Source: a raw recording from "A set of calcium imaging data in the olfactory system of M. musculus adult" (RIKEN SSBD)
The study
In vivo two-photon GCaMP imaging of the adult mouse olfactory system (sensory neuron cell bodies, their axon terminals in glomeruli, and mitral/tufted cells), comparing activity during nasal airflow and during odors at several dilutions.

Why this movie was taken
It is one trial of a concentration series that also includes a blank, other octylamine dilutions and 'Pna' (probably phenethylamine). Here the odor is octylamine 1:300 (inferred from the file label). The mouse is tracheotomized, with artificial sniffing at one cycle per 0.6 s (inferred). GCaMP3 (brighter when calcium rises) is in mitral/tufted cells, probably dendrites in glomeruli (inferred). Both panels show the same 509 x 24 µm strip, 0.66 µm per displayed pixel. Top: gray fluorescence. Bottom: blurred dF/F against the mean of 48-53 s; black no change, red +30%, yellow +80%, white +150% or more, blue -25%, cyan -50%. 207 frames, 0.106 s apart, each the mean of 3 scans, cover 48.0-69.8 s of a 73 s recording. Stimulus times were not recorded; odor onset at about 55 s is inferred and odor end is unknown. No motion or bleaching correction; detector offset not subtracted.

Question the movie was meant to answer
Does fluorescence in the strip change during the trial, and if so where, when, in which direction, and with any relation to the sniff cycle?

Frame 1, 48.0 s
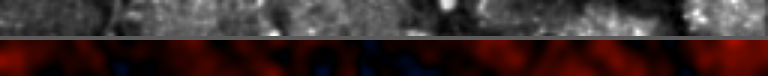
Mitral and tufted cells, the output neurons of the olfactory bulb, are being filmed through GCaMP3, probably in the dendritic tufts they send into glomeruli. The finely mottled patches, tens of micrometres wide, fit neighbouring glomerular neuropil. The dark gaps between them are probably vessels and unlabelled juxtaglomerular cells, and the small, very bright spot in one gap may be a labelled cell body.

In the mouse, sensory neurons expressing the same odorant receptor converge on a glomerulus and release glutamate onto these tufts, while local interneurons inhibit them. Output can therefore rise or fall, glomerulus by glomerulus. Airflow alone can also drive it, because many sensory neurons respond to mechanical pressure. This trial asks how octylamine, an amine odorant, changes activity already paced by artificial sniffs every 0.6 s.

The odor is presumably still about 7 s away, yet the tissue is not uniformly at its baseline mean. Calcium signal is modestly raised, by less than about 30%, in the bright glomerulus at one end, in patches of its neighbours and at the far end, while the middle sits near or slightly below the mean. Airflow-driven or spontaneous activity could produce this, but so could early bleaching, slight movement or noise; one frame cannot show a sniff rhythm.

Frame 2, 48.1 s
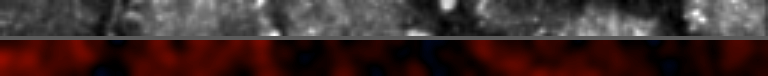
The mitral/tufted tufts show no clear event in this tenth of a second. The calcium signal in the bright end glomerulus slips from about 12% to about 5% above its mean, while the glomeruli toward the opposite end rise to nearly 10%, and the middle stays near baseline.

Such opposite changes argue against bleaching as the main cause, since bleaching would dim the whole strip gradually. Glomeruli can peak at different phases of a sniff, because receptor input and local inhibition reach them with different timing, so a staggered airflow rhythm is possible. GCaMP3 usually takes a few hundred milliseconds to dim after calcium falls, but the reference here is a mean over many sniffs, not a resting level. The true excess over rest is therefore unknown, and a fall of about 7% in 0.1 s could be a real decay as well as noise or slight tissue movement. A sniff-driven change should recur in the same glomerulus about every 0.6 s, or six frames.

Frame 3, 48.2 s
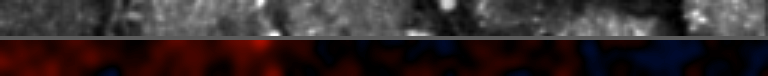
The mitral/tufted tufts at the bright end of the strip are probably between bouts of airflow-driven input, while those in the opposite half stay modestly active. Calcium signal in the bright end glomerulus has now declined across three frames, to its baseline mean or slightly below, and its neighbour has also dipped just below. The opposite half remains raised, by about 7% on average and more beside the gap that separates two glomeruli.

The continued fall makes a real decay of calcium somewhat more likely than single-frame noise. A dip below the mean need not be inhibition: because the reference averages over many sniffs, the trough of any sniff rhythm lies below it. The tissue near the bright end has moved sideways by only about 0.2 µm since 48.0 s, too little to explain the change, although depth movement cannot be measured here. Only 0.2 s has passed, a third of a sniff, so rhythm remains untested.

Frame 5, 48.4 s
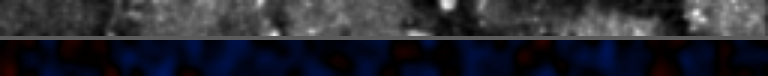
The mitral/tufted tufts have probably reached a shared low point between bouts of input, with the glomeruli arriving there at different times. The bright end glomerulus falls further, to about 6% below its mean, then largely recovers by 48.4 s. The opposite half loses its raised signal later: first beside the gap that had been strongest, then in the farthest glomerulus. Most of the strip now sits at or slightly below baseline, by less than about 10% on average.

A lag of 0.1-0.2 s between the two ends fits glomeruli following one airflow cycle at different phases, and a trough needs no active inhibition. The dark gaps partly share the decline, which scattered or out-of-focus light from neighbouring neuropil would produce, as could a small depth movement from heartbeat or from breathing through the tracheal opening. Sideways movement stays within about 0.3 µm and explains little. If sniffs drive the signal, the bright end should rise again near 48.6 s.

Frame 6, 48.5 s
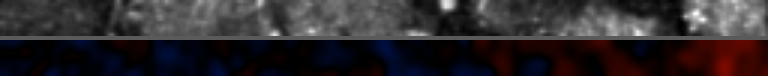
The mitral/tufted tufts in the bright end glomerulus have probably received a new bout of input. Within one frame their calcium signal goes from near or slightly below the mean to roughly 5-15% above it, across most of the glomerulus. Its neighbour rises more weakly and patchily, while the middle and the far glomeruli stay at or slightly below baseline. The glomeruli on the two sides are therefore out of step again.

This rise comes about 0.5 s after the raised signal at 48.0 s, within a frame of the return expected from a 0.6 s sniff. A rise in about 0.1 s is plausible for GCaMP3, which brightens faster than it dims. The glomerulus's fine bright features gain brightness almost in place, so sideways movement explains this step poorly, although a shift in depth could still contribute. With no odor expected yet, airflow-driven receptor input is the likeliest source, but one return does not establish a rhythm.

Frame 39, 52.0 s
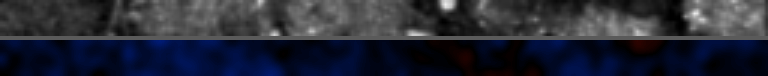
Airflow is pacing the mitral/tufted tufts: before the expected odor, calcium signal in every glomerulus rises and falls about once per 0.6 s sniff, with no lasting change. The swing is largest in the bright end glomerulus, about 8-9% to either side of its mean, smaller in its neighbour and the opposite half, and only 2-3% in the middle and dim end. Each cycle runs in the same order. The bright end peaks first, its neighbour within about 0.05 s, and the middle and opposite half about 0.1 s later. The last cycle shows this: the bright end peaks at 51.6 s, dips below its mean by 51.9 s and is already recovering at 52.0 s, just as the opposite half sinks.

The rhythm holds across the whole interval, which noise or bleaching would not produce. Mechanosensitive receptor neurons, with local inhibition shaping the timing, are the probable source. Airflow is known to drive bulb projection neurons in a glomerulus-specific way [PMC12506969]. The tissue does not move sideways in step with the rhythm, but small depth movements could still contribute.

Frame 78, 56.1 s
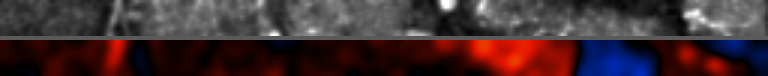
Octylamine has probably reached the nose, and the mitral/tufted tufts now respond selectively. In the glomerular territory just past the gap with the bright cell body, calcium signal jumps at about 55.1 s, from baseline to more than 20% above it within about 0.2 s. It averages about 30% near 55.8 s, up to nearly 50% in the brightest parts, and stays high between sniffs. Thin processes, probably dendrites, rise too: one crosses the strip near the dim end, reaching about 35%, and another lies within the bright end glomerulus, whose neuropil is only slightly raised until 55.8 s and then slips below baseline.

The next territory, about 50 µm wide, follows one more sniff at 55.3 s, then stays at or below baseline and reaches about 10% below at 56.1 s. Lateral inhibition through local interneurons could explain this. So could a fall in receptor input: in another study, suppressed mitral/tufted calcium was nearly always matched by reduced glutamate input [PMC8059884]. The sharp border means what I called the bright end's single neighbour is probably two glomeruli.

The glomerulus beside the dim end is also altered. It misses the first odor sniff, staying about 5-10% below baseline, then rises to about 12% at 55.9 s. The middle rises to about 10% and no longer falls below baseline between sniffs, so its tufts are weakly excited. A depth shift could brighten thin processes, but would not easily give adjacent, lasting opposite changes.

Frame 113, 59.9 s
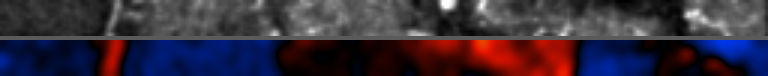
Mitral/tufted tufts in the responding territory are still driven about five seconds after the presumed octylamine onset, but somewhat more weakly, and in step with the sniff. Their peaks have declined from about 32% above baseline to about 25%. At 59.3 s calcium signal averages about 25%, and about 40% in the brightest parts; it sinks to about 10% by 59.6 s and climbs again to about 20% by 59.9 s. The decline could reflect receptor adaptation, growing inhibition or falling odor concentration. The thin process near the dim end stays raised through every cycle and swings with the sniff, its peaks falling from about 40% to about 27%. That rhythm supports a real calcium response in a mitral/tufted dendrite.

The adjacent territory stays below baseline all through, but small sniff swings persist within it, so its input is reduced rather than abolished. The bright end glomerulus's neuropil has joined it since about 56.5 s and averages 8-15% below baseline near 59-60 s, while one process within it stays slightly raised. Lateral inhibition or reduced receptor input probably contributes, although bleaching or a lasting focus shift could also dim neuropil.

The middle stays weakly excited, its peaks declining from about 15% to about 7%. The glomerulus beside the dim end also peaked near 15% at 56.6 s, but that response faded. It and the dim end now swing from about baseline to below it, with their high point at 59.5 s, about 0.2 s after the responding territory.

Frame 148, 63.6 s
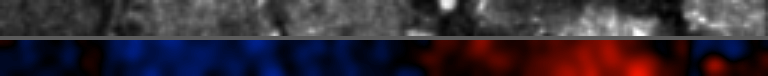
Activity in the mitral/tufted tufts has switched between two adjoining territories. The roughly 50 µm territory held below baseline until 61.0 s follows a sniff at 61.1 s to about 5%, then leaps to about 26% above baseline at 61.8 s. Its next sniff peaks are about 24%, 18% and 17%, with calcium signal near baseline between the last two, at 63.3 s. That 0.6 s return is strong evidence for sniff-paced input. Its active neighbour still reaches about 23% at 61.8 s, so both are active for one sniff; it then declines stepwise to about 9% peaks by 63.6 s.

Other changes bracket the same moment. The glomerulus beside the dim end gives a single burst, to about 13%, at 61.2 s and then falls to about 10% below baseline. The thin process near the dim end returns to baseline by about 62 s, and the middle slips slightly below. Octylamine has therefore probably ended or begun to fade at about 61-62 s. Release from inhibition could let airflow drive the suppressed tufts more strongly, a rebound. Alternatively, falling odor may have passed through a range that excites them: at 1:2700 this same territory was excited during the presumed odor, and many mitral/tufted glomeruli are excited by intermediate concentrations but less so, or suppressed, by higher ones [PMC11908152].

The glomerulus beside the dim end stays below baseline, and the bright end's neuropil does so until it touches baseline at the 63.6 s peak. Lingering inhibition could contribute, as could bleaching or a small focus shift. The tissue's features stay nearly in place, so sideways movement explains the swap poorly.

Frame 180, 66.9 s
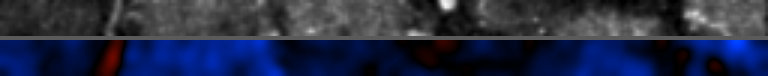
The mitral/tufted tufts have lost the strong late activity, so the switch to the roughly 50 µm territory was transient. Its sniff peaks fall from about 17% at 63.6 s to 11% at 64.2 s and 3% by 64.7 s. Its calcium signal now jumps to about baseline at 66.5 s, then sinks over 0.4 s to about 10% below. This fast rise and slower fall fit one sniff's input seen through GCaMP3. A waning rebound, or clearance of odor from the nose, would explain the step-by-step decline. The first odor-responsive territory fades over the same seconds and sits near baseline.

The glomerulus beside the dim end stays clearly below baseline all cycle. The bright end's neuropil reaches its mean at some sniff peaks but lies mostly below it, while the middle is only slightly low. Uneven bleaching, lingering inhibition or a focus shift could contribute.

The thin process near the dim end is raised again, by about 5%, after climbing slowly from slightly below baseline at 64 s with little sniff rhythm. It is brighter but no thinner. A slow calcium rise or a small depth shift could do this. The slow, unpaced change differs from its earlier 20-40% rise, which began with the presumed odor and followed the sniffs, so it does not undermine that response.

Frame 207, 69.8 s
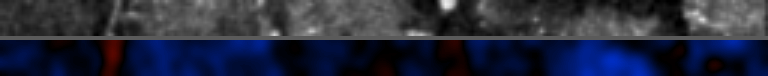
The mitral/tufted tufts have probably settled back to weak, airflow-paced activity, with no odor-like response left. The bright end's neuropil climbs from about 10% below its mean at 69.3 s to baseline at 69.5-69.6 s, then sinks again by 69.8 s. The dim end and the glomerulus beside it come closest to baseline at 69.6-69.7 s, about 0.1 s later. This is the order seen before the odor, which suggests that each glomerulus keeps its own phase within the sniff. The swing is only about two thirds of its earlier size.

The level around which they swing has not fully recovered. The roughly 50 µm territory is least depressed near 69.5-69.6 s, then drops to 10-15% below baseline, and the glomerulus beside the dim end stays below throughout. The first odor-responsive territory and the middle remain only slightly low. The blank trial also ends with the bright end and the glomerulus beside the dim end about 7-9% low, so much of this depression probably needs no octylamine. Uneven bleaching or a slow focus shift would do, with lingering inhibition possible on top.

The thin process near the dim end is still steadily raised by about 5-8%, long after the presumed odor. A focus shift or a slow calcium rise could hold it there.

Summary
Mitral and tufted cells carry the olfactory bulb's output. Their GCaMP3 signal here probably comes from dendritic tufts in several glomeruli, where receptor-neuron input excites them and local interneurons inhibit them. Before about 55 s, all glomeruli swung with a 0.6 s rhythm, by up to 8-9% either side of the mean, the bright end leading the opposite half by about 0.1 s.

At about 55.1 s, the territory beside the bright cell body switched on within about 0.2 s. It averaged about 32% above baseline at 55.8 and 56.3 s, then gave sniff-paced peaks of 22-30% until about 61.8 s, fading over the next two to three seconds. A thin process near the dim end rose with it, to about 40%, and the middle was weakly excited. Meanwhile the adjoining 50 µm territory, and later the bright end's neuropil, fell about 10% below baseline.

At about 61.2 s the glomerulus beside the dim end gave a one-sniff burst. At 61.8 s the suppressed territory leapt to about 26%; its sniff peaks then shrank to baseline by about 66 s, leaving weak rhythm and patchy depression through 69.8 s.

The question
Yes, fluorescence changes, and the movie answers where, when, in which direction and with what rhythm. One territory and the thin process rise from about 55.1 s to about 62 s; the neighbouring territory falls from about 55.4 to 61 s, then overshoots from 61.8 to about 64.5 s. The 0.6 s rhythm is clear before, during and after these changes, and even the suppressed territory keeps a small one. Sniff times were not recorded, but the period matches the artificial sniff.

Cause is answered only partly. In the blank trial the responding territory and the thin process stay within about 10% of baseline, so their responses here probably need octylamine. The blank is not silent, however. The glomerulus beside the dim end rises to nearly 40% there from about 56.2 s, so its changes in this trial need not be specific to octylamine. The blank also ends with lasting dimming in several places, which points to bleaching or drift. The thin process's late, slow rise remains unexplained.

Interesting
1. The suppressed territory became active as the main response ended. At 1:2700 the same territory was excited during the presumed odor. Falling odor passing through an exciting range is therefore a strong alternative to rebound after inhibition, and fits reports that many mitral/tufted glomeruli rise and then fall with concentration [PMC11908152]. The suppression itself may come from reduced glutamate input rather than lateral inhibition [PMC8059884]. I am confident of the swap and unsure of its cause. Imaging receptor terminals or glutamate beside calcium, with odor concentration measured at the nose, would separate these.

2. The responding territory kept following sniffs for about seven seconds with only modest decline, so receptor adaptation and inhibition did not erase the rhythm. I am sure of the rhythm. Recording airflow and odor concentration while changing the sniff interval would test whether the peaks follow it.

3. Glomeruli keep their own sniff phase: the middle and opposite half trail the bright end by about 0.1 s before and after odor, and in the blank. Mechanosensitive input and inhibition may set it. Confidence in the order is fairly high, because it repeats over many cycles without matching sideways movement; depth movement is untested. Imaging with airflow stopped, or the nostril blocked, would test the source.

